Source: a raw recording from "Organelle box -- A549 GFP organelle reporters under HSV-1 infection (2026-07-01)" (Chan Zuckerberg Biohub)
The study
Live A549 human lung adenocarcinoma cells, each well carrying one GFP-tagged organelle marker, are left uninfected or infected with mCherry-tagged herpes simplex virus 1 (HSV-1) at MOI 3 and imaged on a spinning-disk confocal.

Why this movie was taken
It is one of 9 uninfected control fields from well A5, for comparison with 16 infected fields from well B5 with the same marker. It was not chosen for what it shows. Four panels of one field: top left, GFP-tagged G3BP1 (a stress-granule marker), a maximum projection that may not span the cells' whole depth; top right, label-free phase, one plane; bottom left, the mCherry channel for the virus, which fills infected cells, one plane; bottom right, Hoechst (DNA), one plane. No virus was added here. Seven frames, at 0, 3, 6, 9, 12, 15 and 18 h after virus was added to the infected wells; cells can move, divide or detach unseen between frames. 0.351 µm per pixel. Fluorescence is shown at fixed contrast with gamma 0.7 and bright parts can saturate; bleaching, drift and focus are uncorrected. Fields of one well may overlap.

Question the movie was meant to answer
Without virus, how do G3BP1 distribution, cell shape and number, and nuclei look over 18 h, and do they change?

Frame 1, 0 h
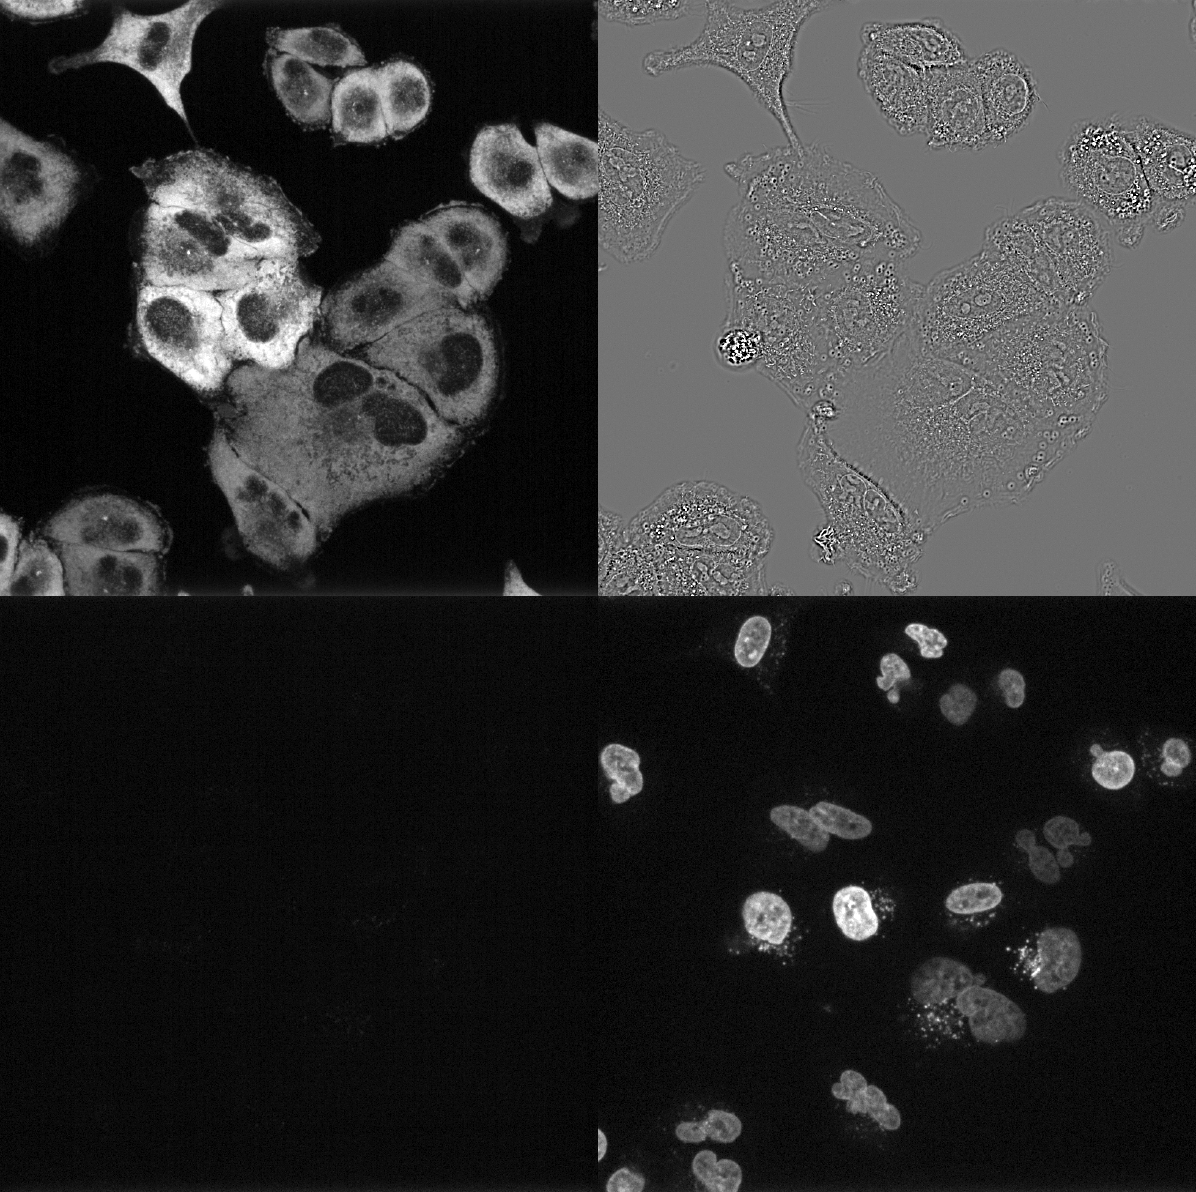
These A549 lung carcinoma cells are in an unstressed-looking baseline state, with G3BP1 dispersed through the cytoplasm and largely excluded from nuclei. G3BP1 is an RNA-binding protein. In other work, when translation initiation stalls and untranslated mRNA accumulates, it binds that RNA and condenses with it into stress granules. HSV-1 is known to counter the host pathways that halt translation, so this uninfected field shows what G3BP1 and the cells do without virus.

No cell shows the many cytoplasmic granules of a stress response. Several carry one or two tiny bright foci close to the nucleus, whose identity is unclear. Small dark gaps in the largest cell's G3BP1 probably mark organelles that exclude it. Brightness differs sharply between neighbours, most likely reflecting unequal expression of the tagged protein, with cell thickness contributing.

The cells lie flat in adherent islands with open substrate between them, and one elongated cell reaches a thin process to an island. Many nuclei are lobed or have small satellite bodies, and the largest cell appears binucleate, suggesting earlier division errors in this aneuploid line. Hoechst specks beside some nuclei may be dye held in lysosomes. No nucleus shows condensed mitotic chromosomes, and the mCherry channel is essentially empty, as expected without virus.

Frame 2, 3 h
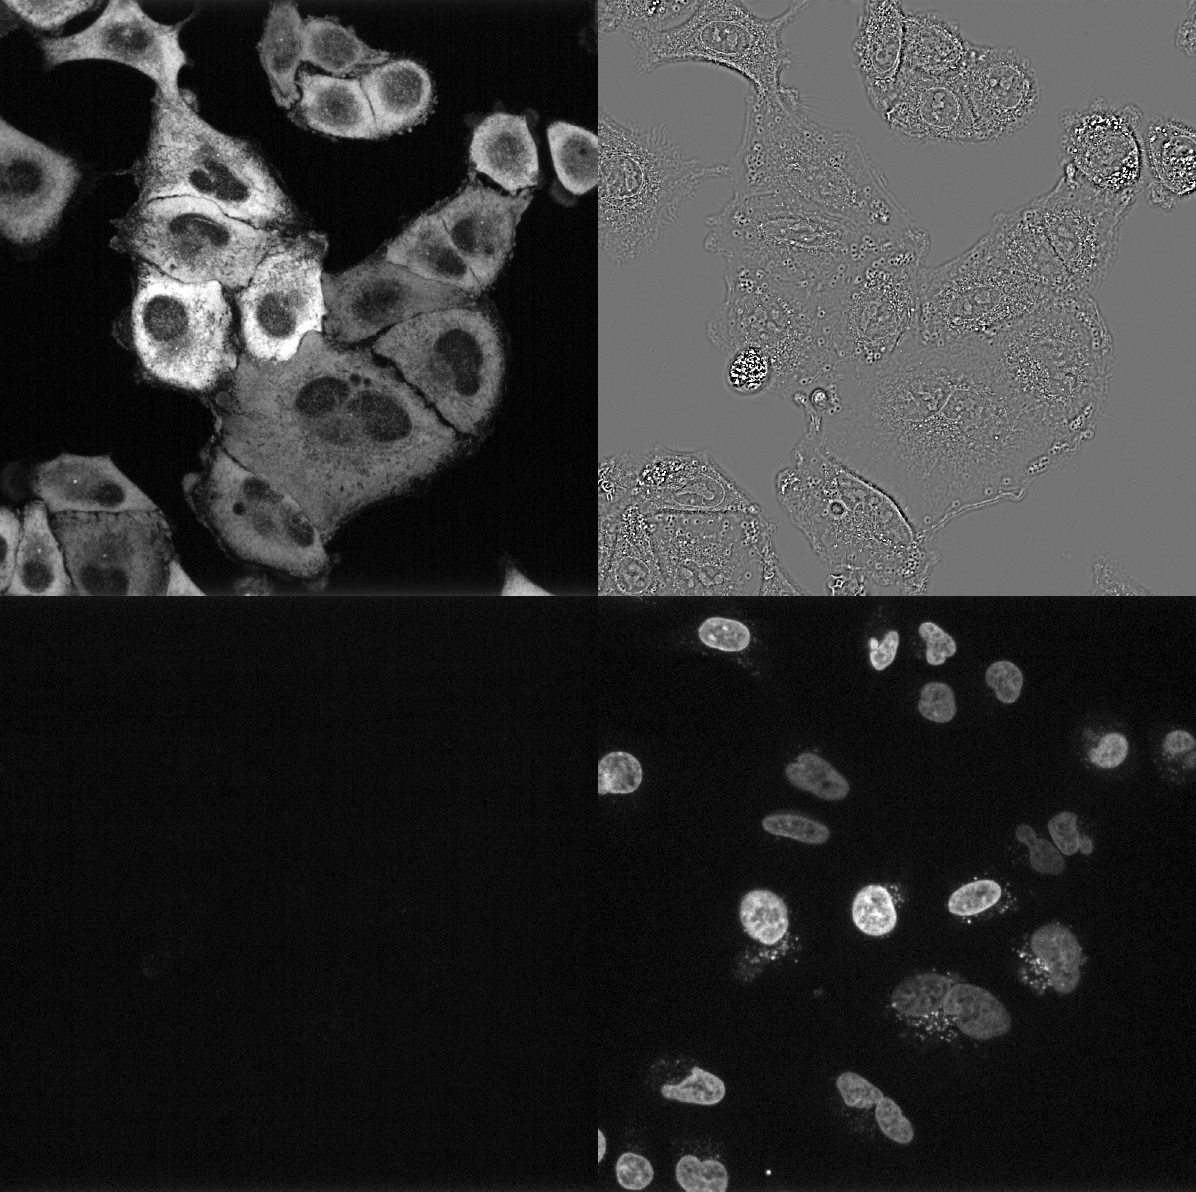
The cells keep crawling and remodelling their contacts while G3BP1 stays dispersed, so three hours of culture and imaging have not triggered visible stress-granule assembly. The occasional juxtanuclear foci remain few, including one in a cell of the lower-left group, and do not multiply as stress granules would.

In the left island, the two uppermost cells have shifted apart: their nuclei, side by side at 0 h, now lie in cells with a clear border between them. The upper one has spread to meet the elongated cell, whose thin process has been replaced by a broad contact. Gaps have opened between the two brightest cells and between the pair at the right edge, one of which now touches the right-hand island. Actin-driven protrusion and junction turnover probably underlie this.

The lowest cell has a round, G3BP1-excluding body with a phase ring and no Hoechst, probably a vacuole. Several nuclei changed outline, so some lobing reflects deformation or tilt through the single plane. No division or death is evident.

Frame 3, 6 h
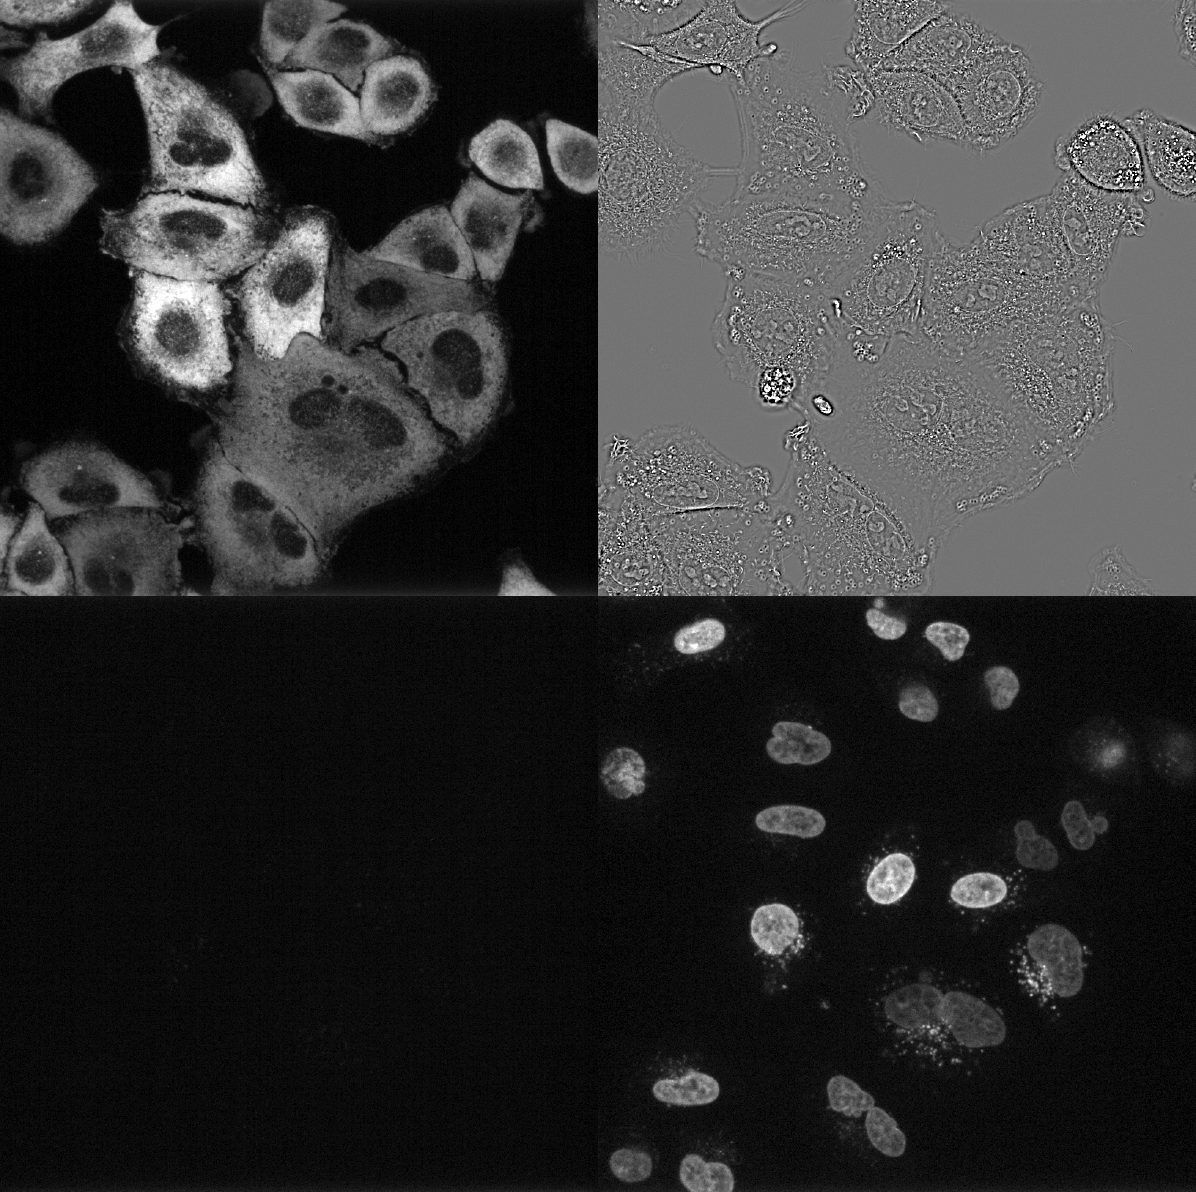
The cells are still moving and reshaping while G3BP1 stays soluble, so at 6 h there is still no sign of the mass RNA condensation seen in a stress response. Foci remain at one or a few per cell.

The uppermost cell of the left island has narrowed and moved toward the elongated cell, opening a cleft behind it, yet their broad contact has shrunk to a corner. The brighter right-hand cell has stretched forward with its nucleus. Protrusion coupled to rear contraction probably drives these shifts, pulling on the nuclei too: one lower-left nucleus has lost its side lobe, while the uppermost cell's is now deeply notched.

The two compact cells at the right edge have blurred Hoechst while neighbours stay sharp, so their nuclei have probably risen out of the plane as the cells thickened. Their nuclei still exclude G3BP1 partially, giving no evidence of mitosis.

The lowest cell's vacuole is gone, while two near the giant cell's paired nuclei persist.

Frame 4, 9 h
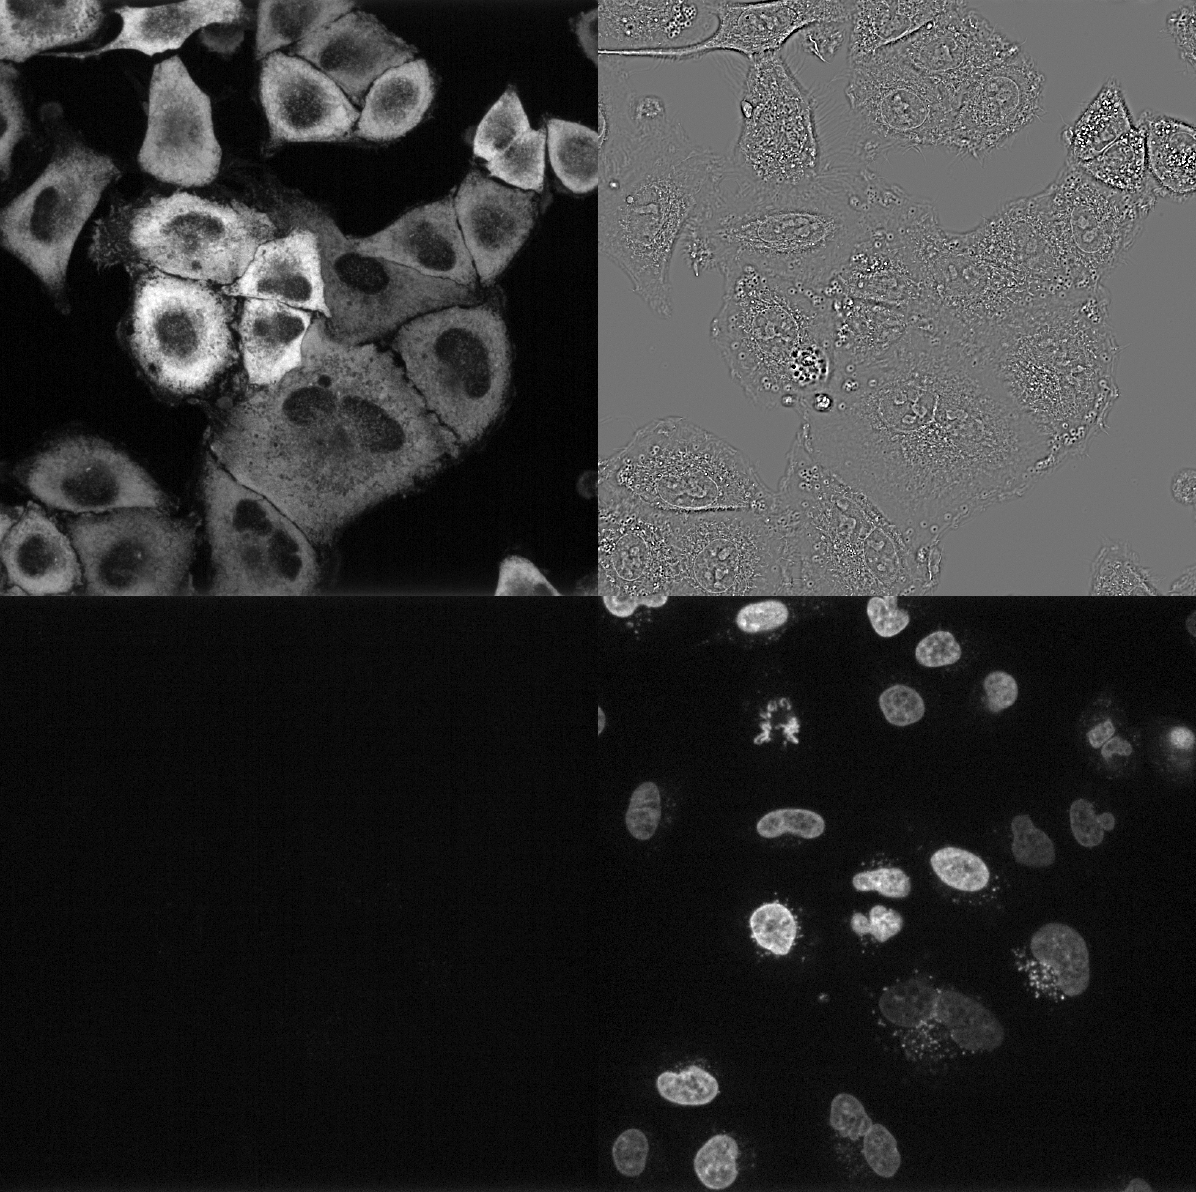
The population is now cycling: two cells have divided since 6 h and a third is in mitosis, so the uninfected cells are proliferating under these conditions. The brighter right-hand cell of the left island has become two similarly bright daughters, consistent with roughly even inheritance of G3BP1. Their nuclei already exclude G3BP1, though both are lobed or indented. One compact right-edge cell has also become two, with small, angular nuclei on either side of a fresh border. Its nucleus still excluded G3BP1 at 6 h, so its mitosis probably fell within this interval. Its equally compact, out-of-plane neighbour remains undivided.

The uppermost cell of the left island has condensed chromosomes in an open ring, probably prometaphase. G3BP1 has entered the space around them: its level over the chromosomes is about three quarters of that in nearby cytoplasm, against about a quarter in the same cell's nucleus at 3 and 6 h, as expected once the nuclear envelope breaks down. The cell has pulled away from the island, leaving fine, probable retraction fibres, while the dimmer neighbour spreads a thin lamella into nearby space.

G3BP1 forms no widespread granules in the mitotic cell, the daughters or their neighbours, so division has not visibly triggered condensation.

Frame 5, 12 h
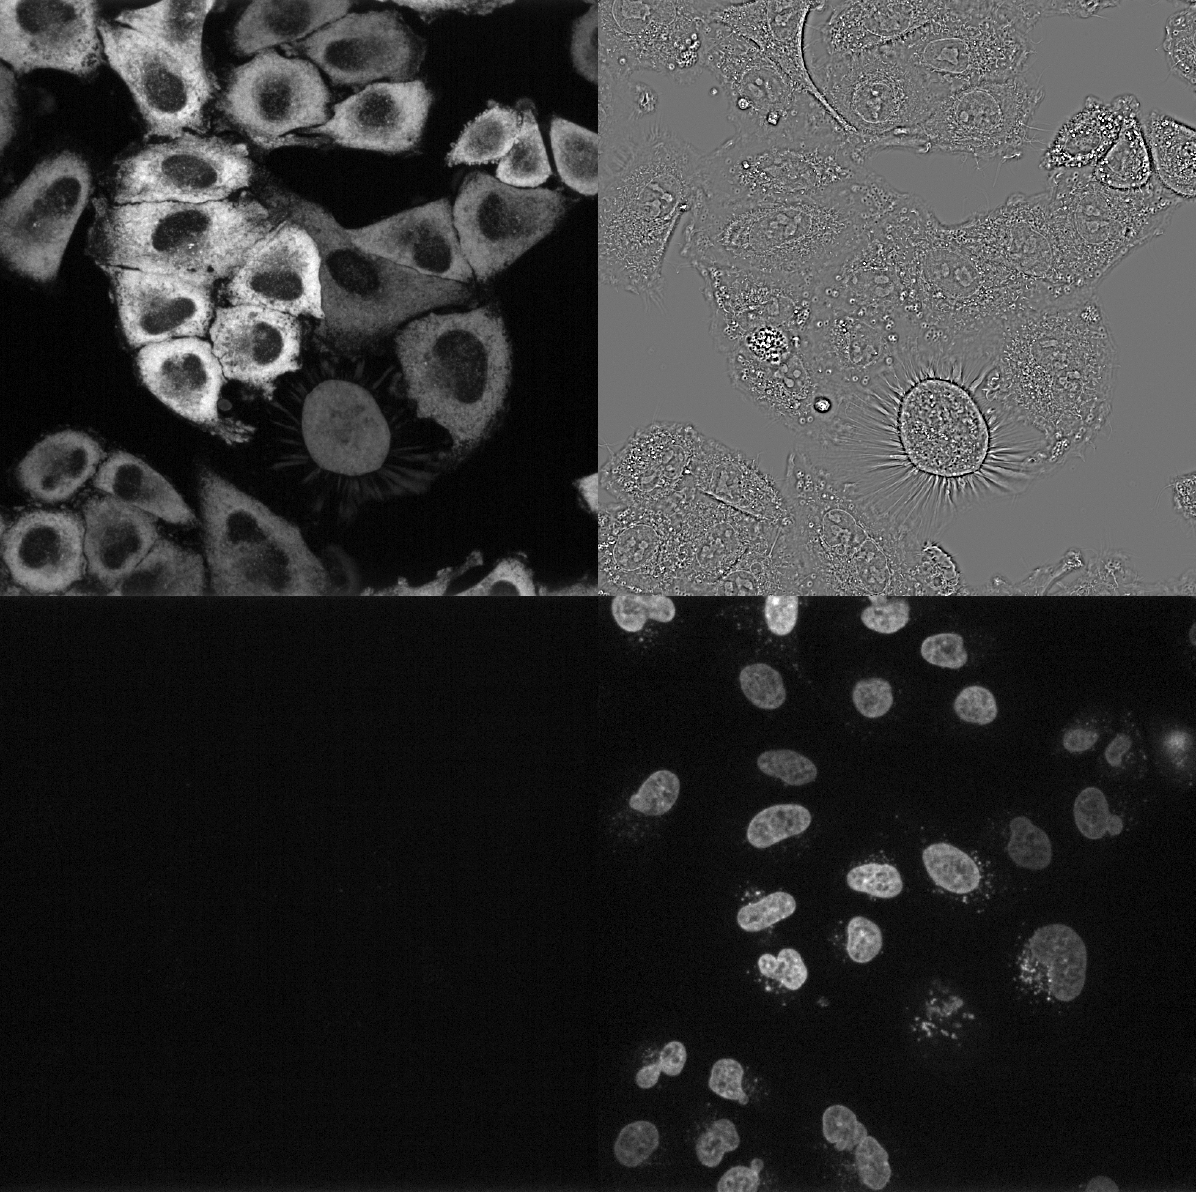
The dividing wave continues, and the giant binucleate cell has now probably entered mitosis. It has rounded into a smooth ball a little over 30 µm across, tethered by radiating retraction fibres, and G3BP1 has entered its former nuclear space. Its two nuclear outlines are gone, but the weak, patchy Hoechst, mixed with its earlier bright specks, does not show how the chromosomes are arranged. If both chromosome sets have joined one mitosis, spindle organisation could be abnormal. Dying cells also round up, but this one is smooth and unfragmented.

The prometaphase cell has apparently produced the two bright cells that now lie one above the other between the elongated cell and the island's top cell. Their nuclei are rebuilt, exclude G3BP1, and each carry roughly half the Hoechst signal of the top cell's nucleus. The island's lower-left cell has also become two, as apparently have two cells of the lower-left group. One daughter there has a nucleus in two lobes or pieces, possibly a segregation error.

G3BP1 remains dispersed even through mitotic rounding. The island's top cell, still undivided, shows a tight cluster of juxtanuclear foci, too local to indicate a general stress response.

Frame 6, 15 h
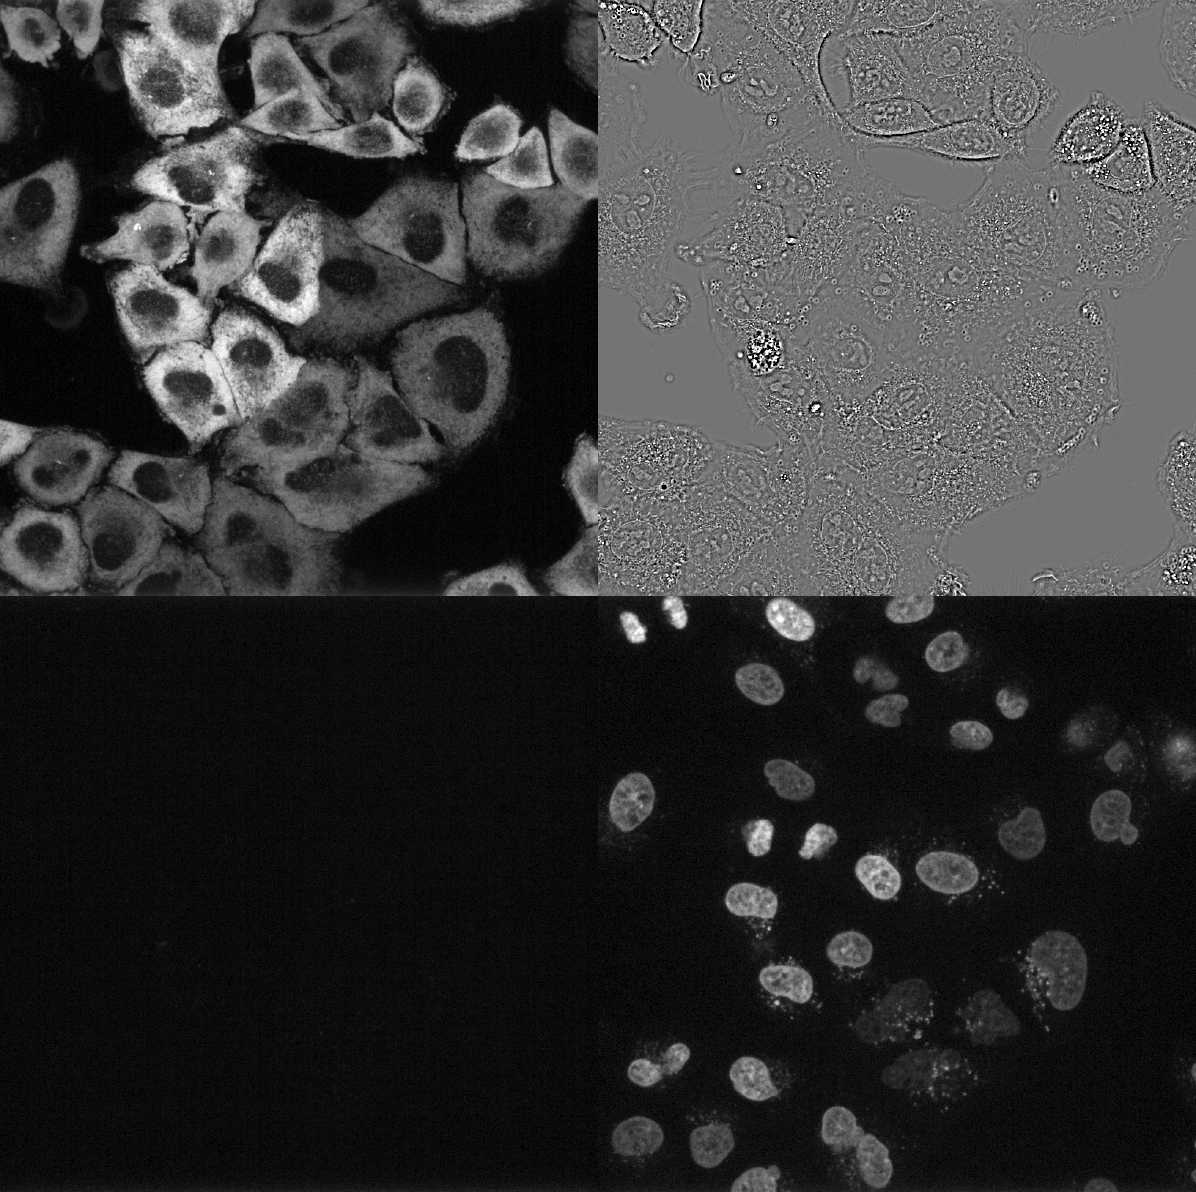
The giant binucleate cell was indeed in mitosis, and it has apparently attempted to split three ways. Three flat lobes with matching moderate G3BP1 now lie where it rounded up, each with its own dim, speckled nuclear group, as if the Hoechst-bright specks were shared among them. Only one lobe has a clear border on every side; G3BP1 runs unbroken between the other two, so cytokinesis was incomplete or is already reversing there. Doubled centrosomes in a binucleate cell could build a tripolar spindle, which tends to divide chromosomes unequally, and the upper-left lobe already shows several G3BP1-excluding nuclear areas. As the lobes respread, they help join the left island to the lower-left group.

Proliferation continues elsewhere. The upper-left corner cell has become two small cells with compact, bright nuclei, probably just out of mitosis, and two cells of the upper group appear to have divided. The left island's former top cell, the one with clustered foci at 12 h, has become two small cells whose nuclei are also compact and bright. Only one of them holds a bright cluster of foci, so it was either inherited unequally or rebuilt.

G3BP1 stays dispersed, with foci in only a few cells, so even abnormal division triggers no visible stress-granule response.

